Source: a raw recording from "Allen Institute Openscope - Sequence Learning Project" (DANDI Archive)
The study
Head-fixed mice on a running wheel passively watch three 2 s natural movie clips (A, B, C: greyscale close-ups of mice and their surroundings) while multi-plane two-photon imaging records four visual cortical areas at two depths each. Random-order sessions come before and after training with the fixed sequence A-B-C. The study asks whether cortical neurons come to predict a learned sequence, and whether this is common to several areas.

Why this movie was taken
It is one excerpt of many recordings, not chosen for its content. Awake male mouse 680787 (102 days, Cux2-CreERT2;Camk2a-tTA;Ai93) has two earlier A-B-C training sessions on record; this is 32 min into another, repeats 320-330 of 500. Lateromedial visual cortex (LM), 151 µm deep. GCaMP6f in upper-layer excitatory neurons brightens when a cell fires. Left: fluorescence; right: the same field as dF/F against each pixel's median in this clip, black 0% to white +26%, so only increases show. 142 frames, about 0.42 s apart, 0 to 59.26 s; each averages 4 raw frames. Pixels 1.2 µm. Clips run back to back: C starts at 0.8 s, A at 2.8 s, B at 4.8 s, then every 6 s. Recorded running speed is 0 throughout. Motion-corrected by the authors, smoothed; bleaching uncorrected; flickering speckle is noise.

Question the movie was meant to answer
Which cells, if any, change in brightness during the minute, when, and does the timing relate to the clips?

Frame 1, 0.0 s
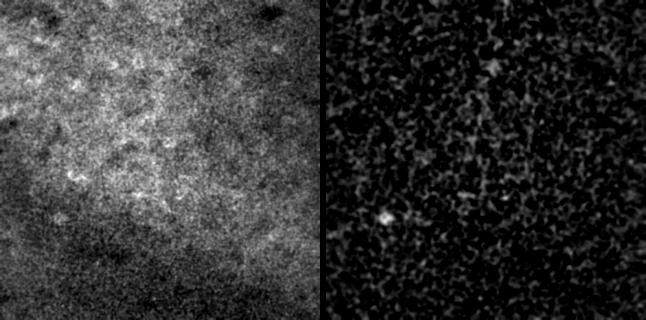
The system is a patch of layer 2/3 in the lateromedial area, a higher visual area that receives much of its drive from primary visual cortex. Its excitatory neurons sit in a mesh of dendrites and axons, with interneurons, glia and vessels here unlabelled. When one of these neurons fires, calcium enters and GCaMP6f brightens within a fraction of a second, then fades over a few tenths of a second after a few spikes and longer after a burst, so each frame reports recent spiking. Silence is weaker evidence: in cell-attached recordings that included this mouse line, most one- and two-spike events went undetected under population-imaging conditions (PMC8060029). In primary visual cortex, responses to a repeated natural movie are brief, sparse episodes whose strength varies (PMC8397750). The experiment asks whether, after repeated A-B-C exposure, cells respond to clip content or also anticipate the next clip.

Now, about 1.2 s into clip B in a stationary mouse, most of the population is quiet. One compact, soma-sized source stands clearly above its own median, at the edge of the dim region, and matches a soft bright spot in the raw fluorescence; it is probably a neuron that has just fired. A second, fainter patch in the upper field could be weak activity or noise. The diffuse glow is mostly neuropil and resting indicator; the dim band probably lies under a surface vessel. One frame cannot tie this cell to B; recurrence every 6 s would.

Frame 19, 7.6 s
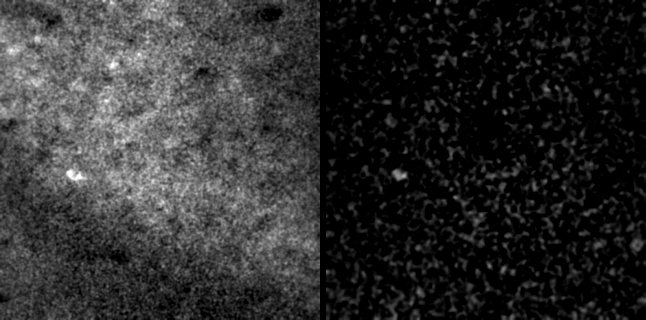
Two neurons fire hard together late in the first B, and one of them returns at the same phase of the next. At 0.4 s, 1.6 s into B, the cell from the opening frame strengthens to the +26% limit, and a neuron bordering the dim band, already bright at rest, reaches it too. Both fade through the switch to C and are nearly clear by 1.3 s.

Different cells then fire in turn. A pair of small sources in the dim region brightens early in C, and single cells in the upper field brighten late in C and around mid-A. Two strong sources are lit just 0.2 s into B, so some of their spikes may date from the end of A. The largest event comes 1.5 s into B, when the band cell again exceeds +26%, a fainter neuron above it brightens, and 0.4 s later a third cell at the field's edge joins. Now, 0.8 s into C, the band cell keeps about +12%, fitting calcium clearance after a burst.

The band cell has now answered late B twice in two clips, while the opening cell rises only weakly the second time. Two repeats could still be chance. The diffuse background is higher during B than early in C both times, possibly pooled neuropil activity.

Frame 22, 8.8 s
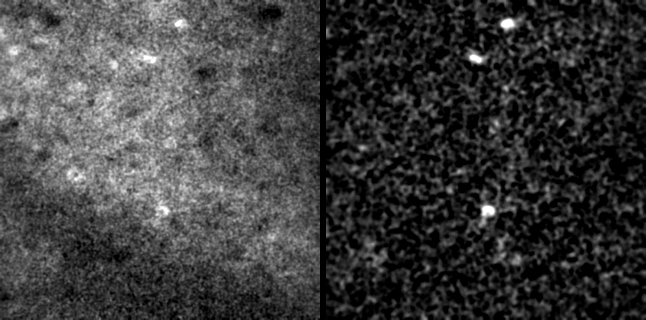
Three separated neurons are now strongly active together at the C-to-A switch, after a quiet stretch in C. The cell bordering the dim band finishes clearing its calcium and is back at its median by 8.0 s, though its soma still looks bright at rest, so that brightness alone does not indicate firing. Through 8.0 and 8.4 s the population stays mostly silent. Then two cells in the upper field and one at the margin of the dim region jump to +26% or more, within about one frame.

The topmost cell already shows a faint rise at 8.4 s, so its firing probably began late in C, before A could drive it. For the other two, the averaging window cannot separate responses to late C, very early A, or anticipation of A. The diffuse background rises as well, consistent with shared input reaching the neuropil, although a small depth shift could contribute. Recurrence near 14.8 s would support a link to the clip sequence.

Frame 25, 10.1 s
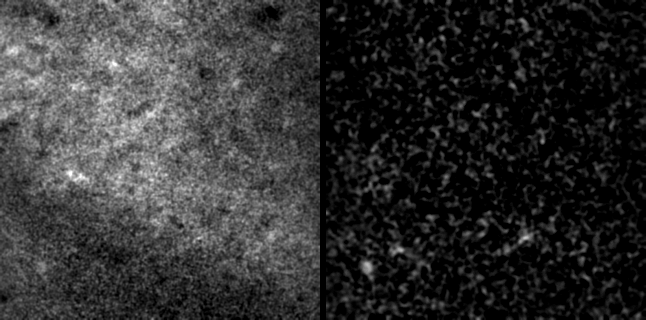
The upper-layer activity moves to other cells as clip A proceeds, and each event is brief. The trio from the switch breaks up within one frame. By 9.2 s, 0.4 s into A, the topmost cell keeps a weaker signal, the other two are close to noise, and a new mid-field cell is weakly raised. At 9.7 s two neighbouring sources in the upper field brighten, with a faint patch near the earlier second cell. By 10.1 s they too have faded, leaving only weak spots in and beside the dim region.

Strong signals lost in about 0.4 s fit GCaMP6f clearing calcium after a few spikes, so each cell probably fired only briefly. The background also drops at 10.1 s, probably because pooled neuropil activity falls. The resting-bright cell by the dim band looks more elongated, but its faint outline varies this much from frame to frame, so it does not establish a depth shift.

One of the 9.7 s pair lies where a cell lit at 3.4 s, 0.6 s into the previous A, so this is probably the same neuron returning 0.9 s into A. Activity there near 15.7 s would support a mid-A response.

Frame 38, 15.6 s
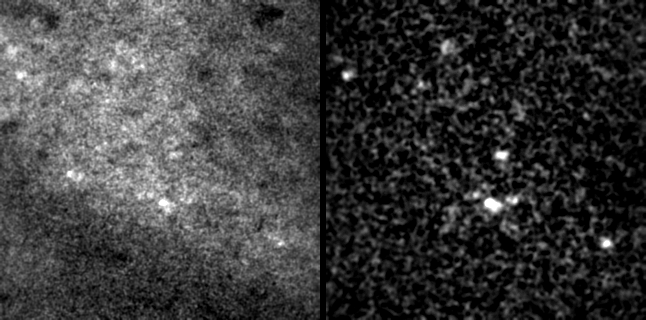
The neuron bordering the dim band fires strongly late in B for the third clip running. At 12.6 s, 1.8 s into the clip, it exceeds +26%, and two partners from the previous B, the neuron above it and the cell at the field's edge, now do too. The opening frame's dim-margin cell is weakly raised 0.4 s earlier. Thin lines around the band cell may be proximal dendrites, fitting a burst whose spikes probably propagate back into them. By 13.9 s all three have cleared. Three strong responses in three B clips make a clip-related response likely, and the returning partners suggest input that reaches several cells.

The population is nearly silent 1.1 s into C, and the background is low again, as it already was late in B. At 14.7 s, just before A, one upper-field cell fires; it lies where the second cell of the 8.8 s trio did, so that neuron recurs at the switch although the trio does not. A mid-field cell then fires 0.3 s into A, where one was weakly raised early in the previous A. At 15.6 s the strongest activity lies near the dim margin, and one of the two sources seen at 9.7 s returns modestly, 0.7 s into A, giving some support for a mid-A response.

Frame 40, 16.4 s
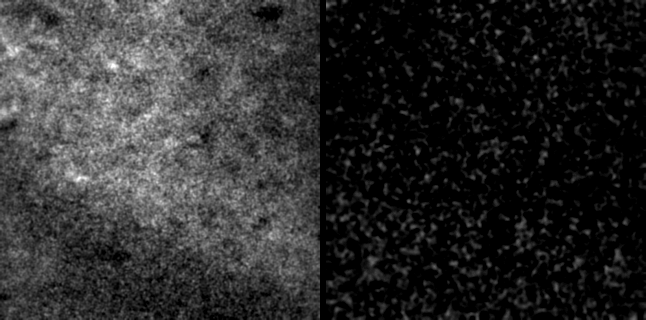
The neurons active early in A fall quiet one after another, and no new cell fires. By 16.0 s, 1.2 s into A, the mid-field source and those near the field edges have returned to the noise, while the strongest cell at the dim margin keeps a small bright core with short processes, probably its soma and proximal dendrites still clearing calcium. The losses fit brief bursts ending.

By 16.4 s the margin cell's remnant is gone too, completing its clearance within about a second of its peak, and the background drops across the tissue. A similar drop came at 10.1 s, also past mid-A, so summed activity in the neuropil may be low at this phase of the clip. The resting-bright cell by the dim band looks more elongated, but its faint outline varies that much between quiet frames, so I would not infer brain movement from it. A small depth shift remains possible without being needed to explain the silence.

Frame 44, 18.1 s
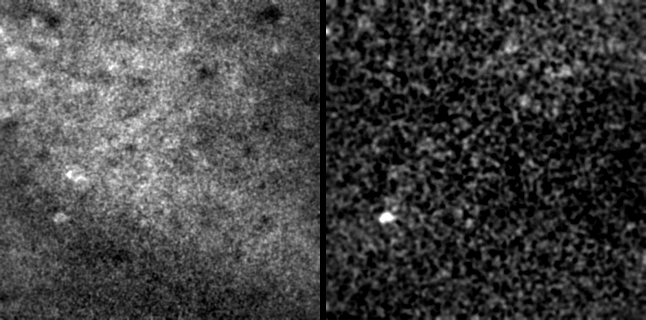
One upper-layer neuron at the margin of the dim region fires about 1.3 s into B, while most of its neighbours stay near baseline. Its soma is undetectable at 17.7 s and exceeds +26% by 18.1 s, fitting fast calcium entry during a few spikes. It lies where the opening frame's cell did, which was strong late in the first B and weakly raised at 12.2 s. This is therefore probably the same neuron returning in the second half of B, in three of four B clips so far with a much weaker rise in the other. The resting-bright cell by the dim band is still close to baseline; its earlier B responses came at 1.5-1.8 s, so it could still fire.

At the A-to-B switch only a brief, small upper-field source appears, gone by 17.2 s. From then the diffuse background climbs across the tissue to its highest level so far. Pooled neuropil activity is the simplest explanation, because the climb is tissue-wide and the newly lit soma stands far above it. The band cell's changing outline is too noisy to show a depth shift.

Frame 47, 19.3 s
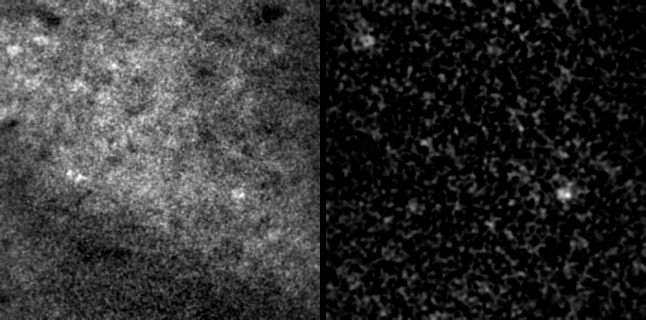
The neuron bordering the dim band fires late in B for the fourth cycle running. It is near baseline at 18.1 s, then exceeds +26% at 18.5 s, 1.7 s into the clip, close to its earlier responses at 1.5-1.8 s. Four responses in four B clips tie it convincingly to the sequence. A fixed order cannot show whether it responds to late-B content or anticipates C.

The dim-margin neuron, itself a repeat late-B responder, stays bright alongside it, and an upper-field cell joins them. The band cell's earlier partner above is not evident and the one at the field's edge is only weakly raised, so its co-active cells vary. The upper-field cell also fired late in the first C, so it is not a B-only cell. All three fall to about half strength or less by 18.9 s and are gone by 19.3 s, when a different mid-field neuron lights, 0.5 s into C.

Background is low early in C again, consistent with reduced neuropil activity. The band cell's surge far exceeds this background change, which favours real firing.

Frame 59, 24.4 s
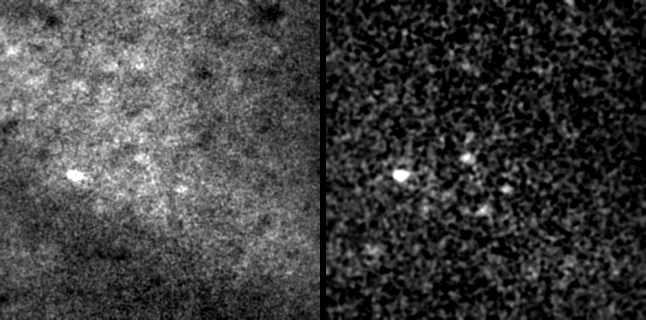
The neuron bordering the dim band fires late in B for a fifth consecutive cycle. It is near its median 0.7 s into the clip and exceeds +26% at 1.6 s, its soma filling in well beyond its resting shape. With all five onsets seen at 1.5-1.8 s, a clip-locked input is much more likely than chance, though late-B content and anticipation of C remain inseparable. Three weaker mid-field sources accompany it, while its former partner above is at most faint, so the co-active group still varies.

Activity also gathers around the C-to-A switch. The upper-field cell that fired at 18.5 s fires again 0.9 s into C, stays raised through late C and is strongest 0.2 s into A, so its activity is long and not set off by A. Two others join it at 21.0 s; one lies where the mid-field cell fired early in the two previous A clips. The late-C cell of 8.8 and 14.7 s is weakly raised at 20.6 s. Thus some switch neurons recur, though the strongest one here is not the cell that led at 8.8 s. All are gone by 21.9 s, and the patch stays nearly silent into early B.

Background rises at both events, probably from shared neuropil input.

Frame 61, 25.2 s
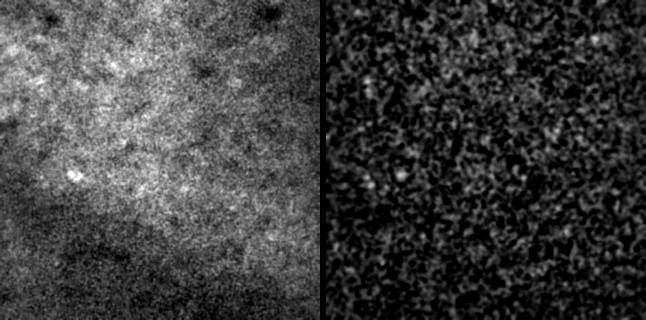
The neuron bordering the dim band sustains its late-B response to the B-to-C switch, then clears quickly. Its signal, already above +26% at 24.4 s, covers a wider area of the soma at 24.8 s, fitting further spikes or calcium still accumulating. A faint thin process beside it may be a dendrite, but is close to noise. By 25.2 s, 0.4 s into C, about +14% is left. In the previous cycle this cell was down to that level by 18.9 s, so the response recurs but its duration varies. Because the rise preceded C, the new clip cannot have started it, although early C could have added spikes to the averaged frame at the switch.

The three mid-field partners are gone by 24.8 s, so they did not share the band cell's longer activity. The partner at the field's edge, strong with it late in two earlier B clips, is now raised to about +12% at the switch, so it returns late and weakly. A few modest sources elsewhere also appear then and fade by 25.2 s. The background stays high into early C this time, unlike previous cycles, so its fall there is not fixed.

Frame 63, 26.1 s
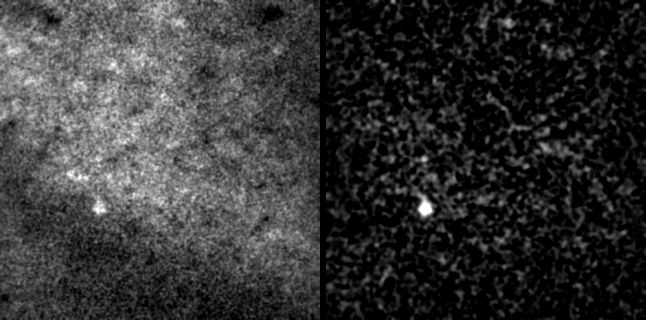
A single upper-layer neuron at the margin of the dim region fires strongly about 1.3 s into C, while the rest of the patch stays mostly quiet. Its soma is undetectable at 25.6 s and exceeds +26% at 26.1 s, with a matching new bright spot in the raw fluorescence. A short stub leaves the soma, probably a proximal dendrite filling with calcium. It was silent at this phase of C in the four earlier cycles, so nothing yet ties it to the clip. It lies roughly 50 µm from the dim-margin cell that fires late in B, and farther from those active early in A, so it is a different neuron.

The band cell is almost back to its median by 25.6 s, completing its clearance. Faint mid-field patches at that moment do not persist. A thin, branched line in the mid-field at 26.1 s could be a dendrite, but it is near noise and appears once. The background also falls, but such a bright, isolated soma points to firing.

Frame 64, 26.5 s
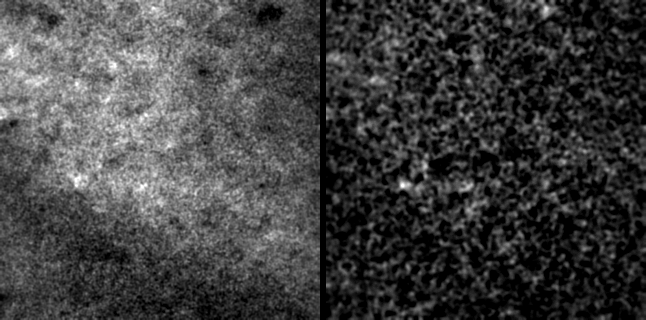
The dim-margin neuron's response ends abruptly: after exceeding +26% at 26.1 s, its soma is down to about +8%, close to the noise, by 26.5 s, 1.7 s into C, and its stub has gone with it. The loss fits a short burst with rapid calcium clearance; other cells in this patch have cleared as fast. The diffuse background rises across the tissue, probably as pooled neuropil activity. A weak signal below the resting-bright cell by the dim band lies off its centre and appears in one frame, so it could be a neighbour, a process or noise rather than firing of that soma.

A modest mid-field patch nearby and a faint source near the top edge also appear. More telling, the upper-field cell that rose late in C at 8.8, 14.7 and 20.6 s is weakly raised again, to about +12%. It is too weak to call a clear response, but the place and phase match, and background rose around those switches too. This suggests a neuron tied to late C or to the C-to-A change.

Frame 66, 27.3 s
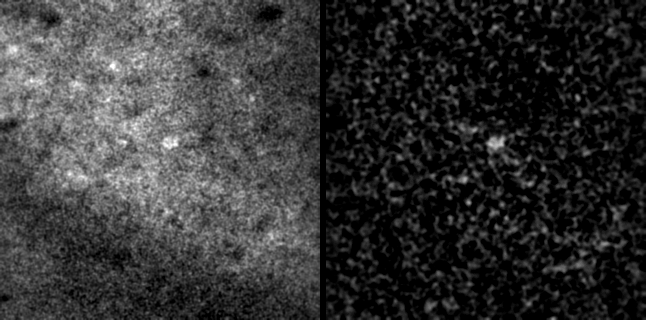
Upper-layer neurons fire together at the C-to-A switch again, while most of the patch stays quiet. By 26.9 s, about 0.1 s into A, a mid-field cell and a cell at the dim margin exceed +26% or nearly so, both matched by new bright spots in the raw fluorescence. A weaker source near the first has a thin process, perhaps a dendrite. Neither strong cell was evident at 26.5 s, but frame averaging cannot separate late-C firing, anticipation or a very early response to A.

The margin cell lies where the margin member of the 8.8 s trio did, and a weak rise occurred there at 2.5-2.9 s, so probably one neuron has fired at three of five C-to-A switches, skipping two. That, more than the changing group around it, strengthens a link to the sequence. The upper-field late-C cell stays weakly raised, while the faint top-edge source does not strengthen.

By 27.3 s the margin cell is lost and the mid-field cell keeps a weaker, broader signal, fitting calcium clearance. Background, at its highest of the clip so far at 26.9 s, falls at the same time, as expected if the neuropil shares the switch-related input.

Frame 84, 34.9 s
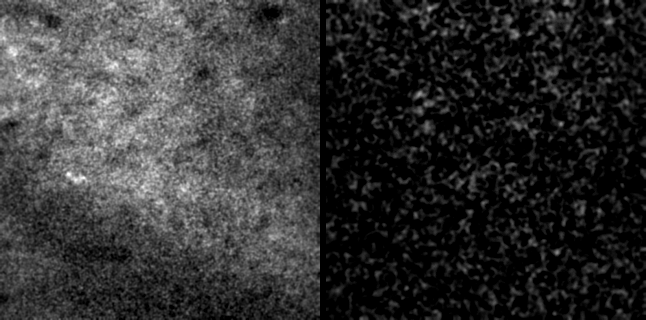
Clip-linked neurons keep returning in this cycle, one of them much weaker than before. The neuron bordering the dim band rises only about +6% at 30.7 s, 1.9 s into B, against at least +26% in the five earlier B clips. Its clear ring at 33.6 s carries no dF/F rise, fitting resting GCaMP6f excluded from the nucleus, so it was still in view and the weak response probably means fewer spikes.

An upper-field soma reaches about +25% at 31.1 s, 0.3 s into C, and is lost one frame later; spikes at the end of B could contribute. At 31.9 s, 1.1 s into C, the dim-margin neuron of 26.1 s fires again to the display limit, close to its earlier phase, and is still raised at 32.4 s. Then at 32.8 s, around the C-to-A switch, the other dim-margin neuron, active at 8.8 and 26.9 s, exceeds +26% almost alone. So this switch cell does not need its former partners.

Other firing is looser. The upper-field cell seen in mid-A at 3.4 and 9.7 s fires 0.2 s into B instead, weakening that link. At 34.9 s, just into B, only faint upper-field patches appear, too weak to call firing.

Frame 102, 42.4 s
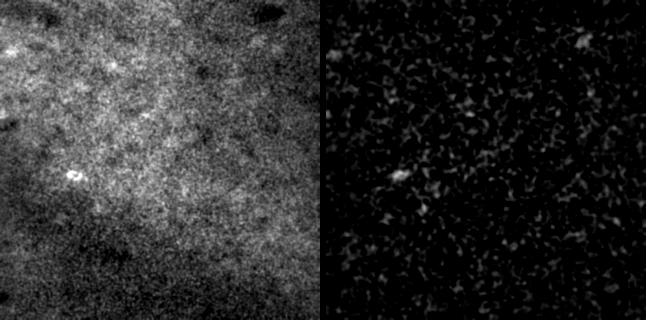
The neuron bordering the dim band answers late in both B clips, at about half its former display-limit signal or less. It rises to about +15% at 36.6 s, 1.7 s into B, and about +14% at 42.4 s, 1.6 s into the next B, each time for one frame. Its partner above fires with it at 36.6 s, as at 6.3 and 12.6 s, and the late-B dim-margin cell is weakly raised in both clips. Seven B clips in seven now share this phase. The timing holds while strength falls, and late-B content and anticipation of C remain inseparable.

The mid-C dim-margin neuron fires for a third cycle running, 1.0 s into C, and stays at the display limit until 38.2 s, with another cell near the band cell. Having been silent in the four cycles before 26.1 s, it shows that a clip-timed response can appear and strengthen within a minute. Just before the C-to-A switch (38.7 s) the upper-field late-C cell is modestly raised again, while the switch cell is silent.

Other neurons fire more loosely. The upper-field cell of 3.4 and 9.7 s returns 0.7 s into A, one mid-field cell is strong as A gives way to B, and another in the upper field peaks 0.8 s into B. All are quiet by 42.4 s.

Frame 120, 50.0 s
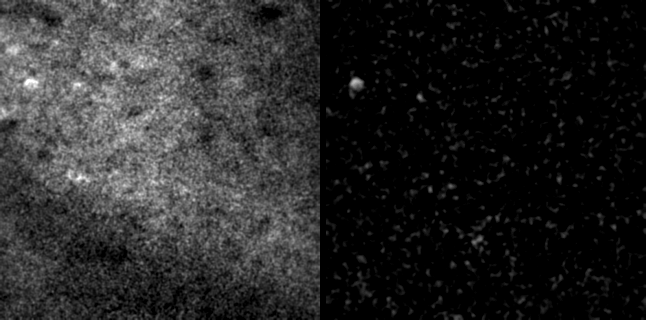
A group gathers late in C, before the C-to-A switch, and late B again engages its usual cells. A mid-field neuron starts firing 1.3 s into C (44.1 s) and reaches +26% at 44.6 s, when a second mid-field cell is strong and the upper-field late-C cell is weakly raised. The first is still lit 0.2 s into A. Since all rose before A, late-C content or anticipation drove them; the dim-margin switch cell stays silent.

Late in B, the dim-margin neuron of the opening frame fires strongly at 48.3 s, 1.5 s into the clip. The band cell rises weakly, to about +5% and then +10% at 48.8 s, so its peak falls at the end of B and is smaller than in early cycles. Its edge partner is also weakly raised then. At 48.8 s a mid-field cell near the dim margin is strong and well-separated cells join it; that averaged frame cannot separate late-B firing from the first response to C.

Early in C, an upper-field soma fires at 49.2 s, at the phase where one fired at 31.1 s in the same place. It dips, then fires again by 50.0 s almost alone. The background is low there and also 1.4 s into A, as in earlier A clips, so clip-linked neuropil activity remains possible.

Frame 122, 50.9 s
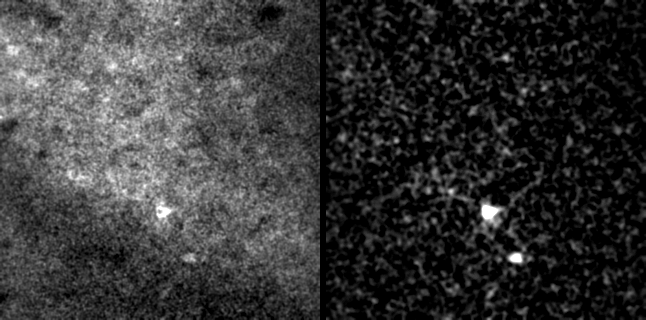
Two upper-layer neurons at the margin of the dim region fire strongly around the C-to-A switch. Both reach the display limit or nearly so at 50.9 s, about at the onset of A, with matching new bright spots in the raw fluorescence. The larger has a triangular, pyramidal-like soma with a darker centre, fitting GCaMP6f excluded from the nucleus. Faint thin lines reach away from it on both sides, probably dendrites filling with calcium as spikes propagate back. At 50.4 s, late in C, its place is still at baseline, so the rise falls within one frame of the switch. As before, averaging cannot separate late C, anticipation and early A.

The larger cell lies where the margin cell fired at 8.8, 26.9 and 32.8 s, with a weak rise at 2.5-2.9 s. One neuron has therefore answered five of nine C-to-A switches, four strongly, and its timing is consistent even though it skips some. The smaller cell was weakly raised at 8.8 s too, so this pair has met before.

The upper-field soma keeps about +12% at 50.4 s and is largely gone by 50.9 s, fitting calcium clearance. Background rises with the pair, as at earlier switches, probably as shared neuropil input.

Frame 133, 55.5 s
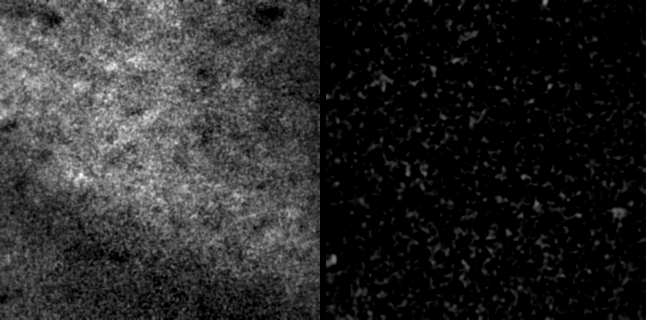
The two dim-margin neurons from the C-to-A switch finish their burst quickly. The larger still shows about +18% at 51.3 s, only a faint patch at 51.7 s, 0.9 s into A, and nothing clear by 52.5 s, as calcium clears. A source cut by the top edge of the field, visible in both signals, then brightens 1.7 s into A and fades just after B begins; it is probably another neuron firing late in A.

The late-B cells return, weakly. The dim-margin neuron of the opening frame rises to about +15% at 54.2 s, 1.4 s into B. At 54.6 s, 1.8 s into the clip, the neuron bordering the dim band rises about +8%, having been near its median 1.0 and 1.4 s into B, and two mid-field neurons brighten modestly, one of them the cell that fired at 48.8 s, late in the previous B. The band cell has now risen in the late-B window of all ten B clips, but every response since 30.7 s has been smaller than each of the first five. Its timing is kept while its gain falls.

By 55.5 s, 0.7 s into C, the patch is nearly silent and the background low again, while two weak sources near opposite edges remain uncertain.

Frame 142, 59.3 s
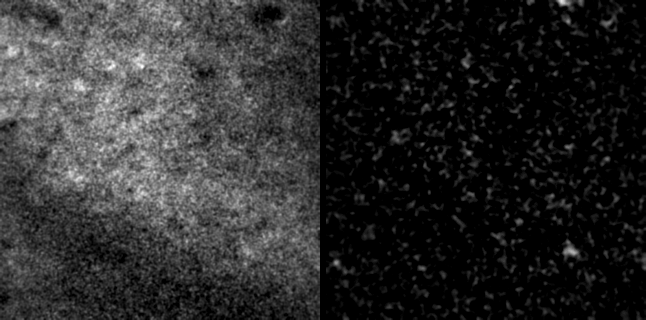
One upper-layer neuron starts responding before the last C-to-A switch. An upper-field cell is weakly raised 1.5 s into C (56.3 s) and close to the display limit at 56.7 s, just before A, matched by a bright raw spot. Its early start means A did not trigger it. It is lost by 57.2 s. It lies where a cell fired once before, midway through the first A, so nothing ties it to the switch. The known switch cells join only weakly: the smaller dim-margin one at 56.7 s, the larger rising to about +13% at 57.6 s, 0.7 s into A and later than usual.

Different cells then brighten briefly: one at the top edge early in A, two separated cells mid-A, one beside the dark upper vessel at the B switch, and one near the dim margin 0.5 s into B.

The neuron bordering the dim band stays near its median, but the clip ends before its late-B window. Over the minute its late-B response, present in every complete window though weaker in the second half, is the clearest clip-related timing. Other cells recur late in B, in late C or around the switch to A, though they skip repeats. Testing prediction requires comparison with random order.

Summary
Layer 2/3 excitatory neurons in LM combine input from primary visual cortex and local circuits. Calcium entering during spikes brightens GCaMP6f. In this resting mouse most of the population looks quiet, while single cells or small groups fire briefly and usually clear within about 0.4-1 s.

One neuron bordering the dim band rises late in every B seen to its end, ten of ten. It reaches the +26% display limit in the first five (0.4, 6.3, 12.6, 18.5, 24.4 s), then only about +6 to +15% in the last five (30.7, 36.6, 42.4, 48.8, 54.6 s). Three other cells share late B less reliably: the dim-margin cell of the opening frame (strong at 0.4, 18.1-18.5 and 48.3 s, weaker in several others), one above the band cell (6.3, 12.6, 36.6 s) and one at the field's edge (6.7, 12.6 s).

A second dim-margin neuron fires around the C-to-A switch (8.8, 26.9, 32.8, 50.9 s), and an upper-field one in late C or at that switch (8.8, 14.7, more weakly 20.6, 38.7, 44.6 s). A mid-field cell fires early in A (9.2, 15.1, 21.0 s). A third dim-margin cell fires about 1.1 s into C, in three consecutive cycles only (26.1, 31.9, 37.8 s). Many others fire once or at scattered phases.

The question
Largely answered for timing. Several cells change with the clips. The band cell's response is visible 1.5-1.9 s into B and absent at matching phases of A and C. The late-B, late-C, early-A and switch cells recur at their own phase more than expected when each cycle is shifted in time at random. Most are unreliable from repeat to repeat, like the sparse movie episodes of varying gain reported in primary visual cortex (PMC8397750).

This movie alone cannot separate content from anticipation, because order is fixed. A later random-order recording of the same field in this mouse helps. There, the edge cell fires late in most B clips and the cell above the band cell in three of seven, followed variously by A, B or C. The late-C cell fires at the end of C before B or grey. For these cells clip content suffices. The band cell responded clearly only once there, late in a B followed by A, so its case stays open. Neither recording shows what training changed or compares areas.

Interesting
1. The band cell keeps its timing but loses strength: each of its last five responses is smaller than each of the first five. Its resting glow falls only about 6% between the halves, close to its surroundings, so focus or bleaching alone is unlikely. Adaptation or falling arousal could explain it; the other late-B cells show no such clean decline. Test by extracting its trace over all 500 repeats with pupil size.

2. The mid-C cell is silent for four cycles, fires strongly in three, then stops. This could be a change of brain state or gaze bringing a clip feature into its receptive field. Confidence is moderate, from one cell. Test with eye tracking over the full session.

3. Tissue-wide background follows the clips: highest at the C-to-A switch, lower in the middle of C and lowest in the second half of A, although the wheel is still. Pooled neuropil activity is the simplest cause. The resting pattern shows no resolvable plane change that follows it, but small movements or stray light are not excluded. Test by averaging over all repeats with face video and a calcium-independent reference signal.

